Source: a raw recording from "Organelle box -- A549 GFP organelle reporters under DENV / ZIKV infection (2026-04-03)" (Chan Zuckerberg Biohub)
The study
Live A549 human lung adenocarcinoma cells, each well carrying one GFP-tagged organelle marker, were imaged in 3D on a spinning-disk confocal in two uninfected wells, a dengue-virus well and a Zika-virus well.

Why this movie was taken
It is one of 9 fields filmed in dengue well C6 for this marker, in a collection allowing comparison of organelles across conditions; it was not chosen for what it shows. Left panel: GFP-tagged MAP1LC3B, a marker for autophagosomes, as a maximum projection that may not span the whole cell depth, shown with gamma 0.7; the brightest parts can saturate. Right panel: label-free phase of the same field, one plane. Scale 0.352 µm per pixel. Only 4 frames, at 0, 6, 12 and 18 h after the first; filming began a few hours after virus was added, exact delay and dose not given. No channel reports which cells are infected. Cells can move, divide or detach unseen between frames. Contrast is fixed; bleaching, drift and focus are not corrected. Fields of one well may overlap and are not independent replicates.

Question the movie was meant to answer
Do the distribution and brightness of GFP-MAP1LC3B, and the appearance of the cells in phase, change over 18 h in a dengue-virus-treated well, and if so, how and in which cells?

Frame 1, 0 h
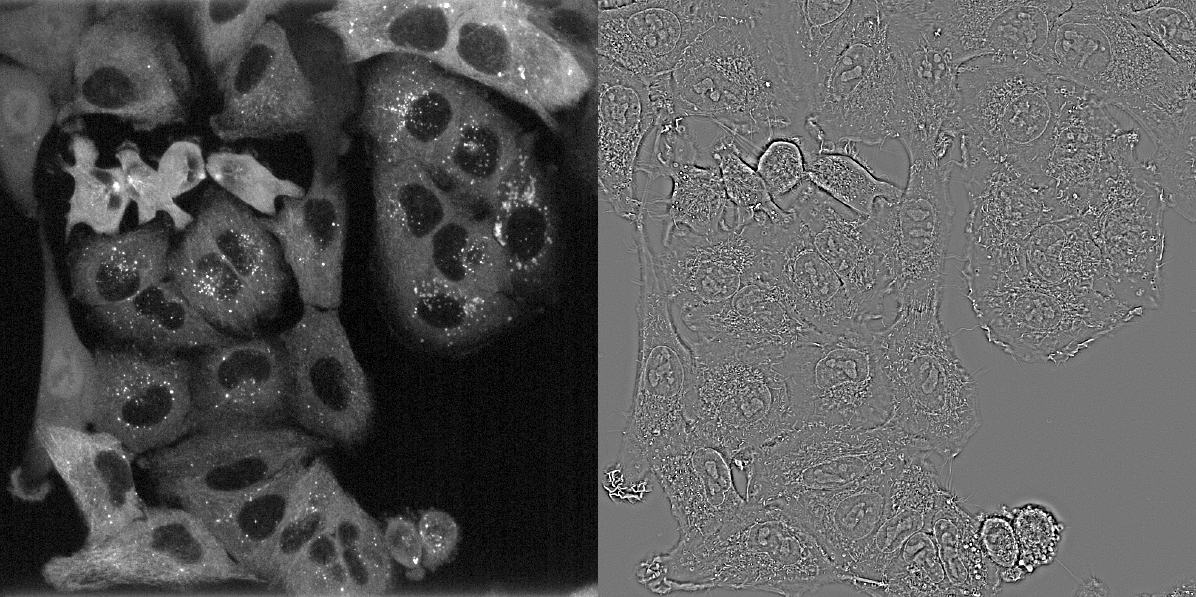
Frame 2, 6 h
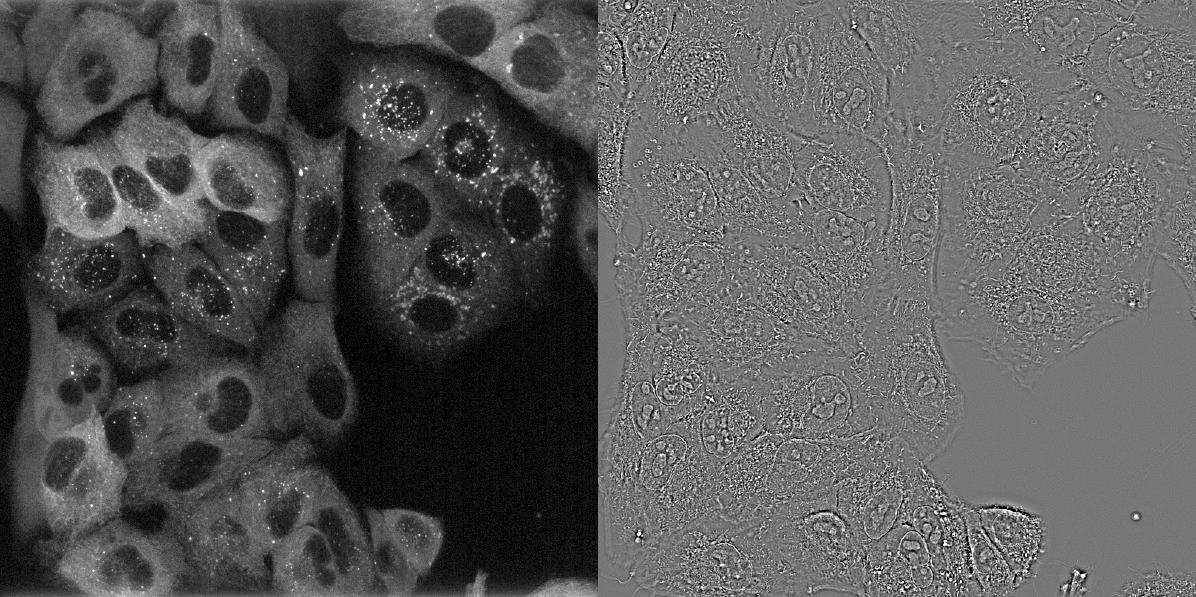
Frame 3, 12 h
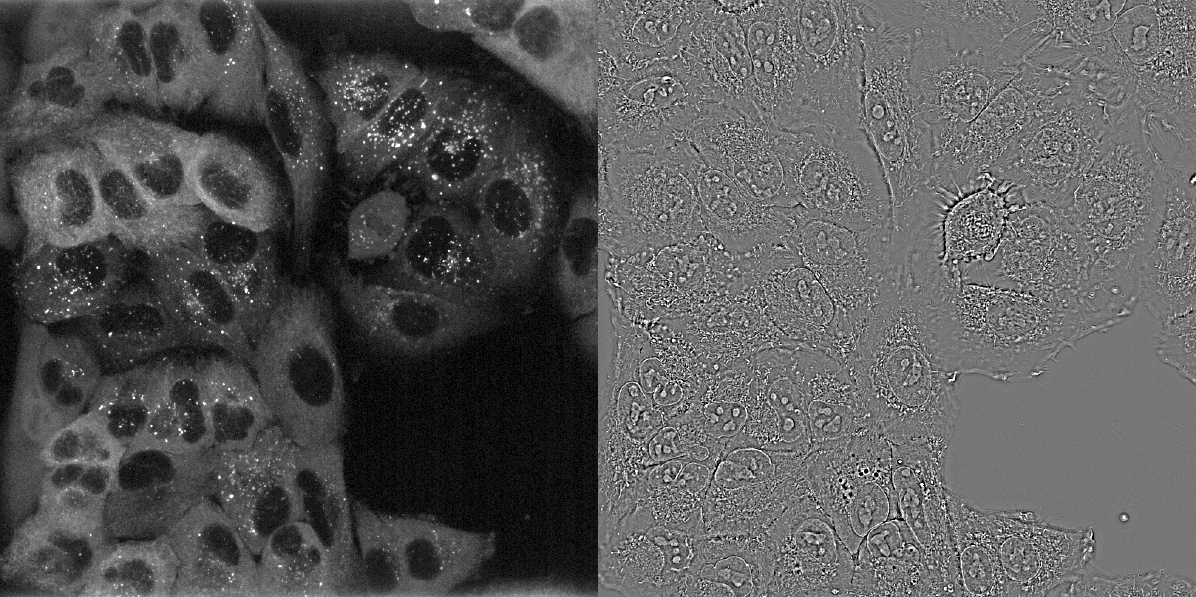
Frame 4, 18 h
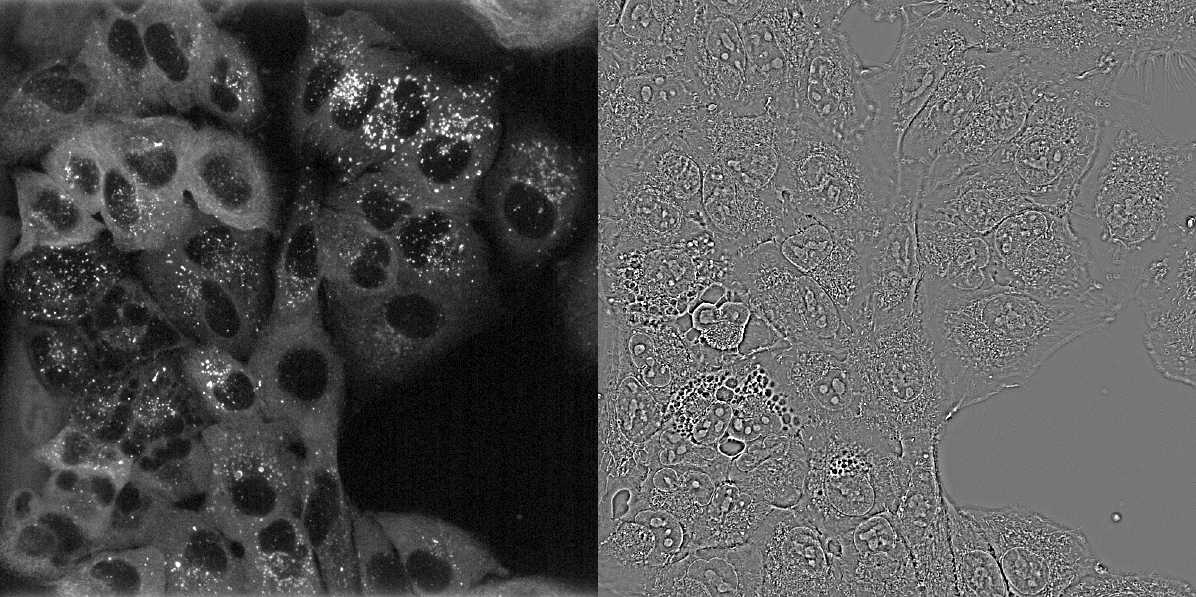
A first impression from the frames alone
Late vacuolation confined to a cluster of neighbouring cells, with one earlier case nearby. Seen: at 12 h one lower A549 cell has small clear vacuoles. By 18 h a contiguous left-of-centre group is packed with sharply outlined compartments, while the island and most other cells are not. Nuclei remain visible and the cells stay attached. Established: flavivirus infection can swell ER-derived membranes, and methuosis or endolysosomal swelling looks similar. Inference: the clustering could be a focus of cell-to-cell infection, but kinship, local crowding or a shared nuclear defect would also cluster it. Infection is not reported.

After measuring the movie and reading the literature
Some dengue-well cells fill with clear vacuoles
In all three fields opened from one dengue-treated well, a few lung cells filled late with sharply outlined clear compartments, while none did in two uninfected fields; whether those cells were infected was not tested.

What cannot be tested comes first: no channel marks infected cells, there is one dengue well, and no ER or endolysosomal marker is present. Cause and mechanism are therefore open.

What is seen: a few cells fill with clear compartments late in this dengue-well movie. At 12 h one lower cell has a few dark, rimmed spots near its nucleus. By 18 h it has a compact patch, and about three or four cells left of centre show a honeycomb, coarse peripheral vacuoles, or large polygonal spaces around a shrunken cell. Those last spaces may be retraction gaps. One adjacent cell is spared, so the group is loose.

A count of clustered, rim-enclosed dark spots was positive in 3 of 3 dengue fields: 22 at 18 h here, 9 at 12 h in DENV_5, 6 and 58 at 12 and 18 h in DENV_2, the last with a few hits on debris. It was zero in 2 of 2 uninfected fields and in the one Zika field. The images agree. The three dengue fields share a well, so they are one replicate, and three against two fields could fall this way by chance one time in ten. The detector was the third version tried; a looser one did not separate the wells.

The phase image is one reconstructed plane and GFP is a projection. These could hide vacuoles at other depths or blur the pairing of LC3 with vacuoles, but they would hardly make a honeycomb in some cells beside normal ones, with matching dark holes in GFP. Interiors are darker than rims in GFP in 76-89% of detections. LC3 spots are not enriched at vacuoles, but that test was not validated. By eye, the brightest LC3 puncta are in the island, which lacks vacuoles, while one or two LC3 rings do lie near vacuoles in the lower cell.

I favour a late change associated with dengue exposure, at about even odds, over stress peculiar to this well or spontaneous vacuolation. A focus of cell-to-cell spread is not shown: no clustering statistic was run, and in the other two dengue fields vacuolated cells are single or separated. In DENV_5 the vacuoles are gone from their site at 18 h, with the cell's fate unknown.

The archive record does not mention vacuoles. The nearest work read is a review describing ER-derived vacuoles and paraptosis-like death in Zika-infected cells; dengue exposure also vacuolates blood monocytes. New here is only the live, label-free sighting in dengue-exposed A549 cells. Viral antigen staining of the same cells and more wells would decide.

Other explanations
1. Well-specific stress or bystander response (cytokines, medium, debris), about 30%. For: one well only; dying cells and debris present. Against: absent in two uninfected wells; no direct test.
2. Spontaneous vacuolation or methuosis in K-Ras-mutant A549, about 15%. For: A549 carries K-Ras G12S (abstract PMC9267113). Against: 0 of 8 uninfected frames, but the other 15 uninfected fields were not seen.
3. Artefact of focus, reconstruction or display, below 5% for the honeycomb. Against: neighbours in the same frame are normal and GFP shows matching dark holes.
As to what the compartments are (separate question): swollen autophagosomes are unlikely for most, by eye and by a weak measurement; lipid droplets are unlikely because contrast is opposite to nucleoli (inference). The polygonal spaces around the shrunken cell are about as likely retraction gaps as vacuoles. Kinship could also explain neighbours sharing the state; untestable at 6 h intervals.

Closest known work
Nearest, passages read: PMC6971992, a review stating that time-lapse and electron microscopy showed extensive ER-derived vacuoles in Zika-infected cells followed by paraptosis-like death, citing Monel 2017 EMBO J (primary not opened). Same: large late vacuoles in a flavivirus setting. Different: Zika, with ER origin and infection shown.
PMC8121593 (passages read): dengue added to whole blood vacuolates monocytes (82.5% vs 24.1% mock, 24 h), linked to TNF-alpha. Different: phagocytes, stained smears.
PMC9267113 (abstract only): methuosis in A549 after jaspine B; same cell line, other trigger.
PMC4823927 (abstract only): dengue-induced autophagy protects cells; its abstract does not mention vacuolation.
Left as new: only the live label-free view in dengue-exposed A549 cells; infection and mechanism are not shown.

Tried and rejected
Loose dark-spot count: rose in uninfected1_4 as much as in DENV_6 (435 and 430 at 18 h), rejected as granular texture. Strict count: no clusters even where vacuoles are obvious. The final count is a third version, tuned after seeing the images, so it is descriptive. Fixed-window GFP medians: honeycomb area 40.2 to 24.9 from 12 to 18 h, four bright cells 70.8 to 56.7, right neighbour 40.2 to 37.0; cells move through windows, so no GFP loss is claimed. DENV_5: vacuoles absent at that site at 18 h; reversal, movement or death cannot be told apart. Spatial permutation not run: few cells, unclear boundaries.

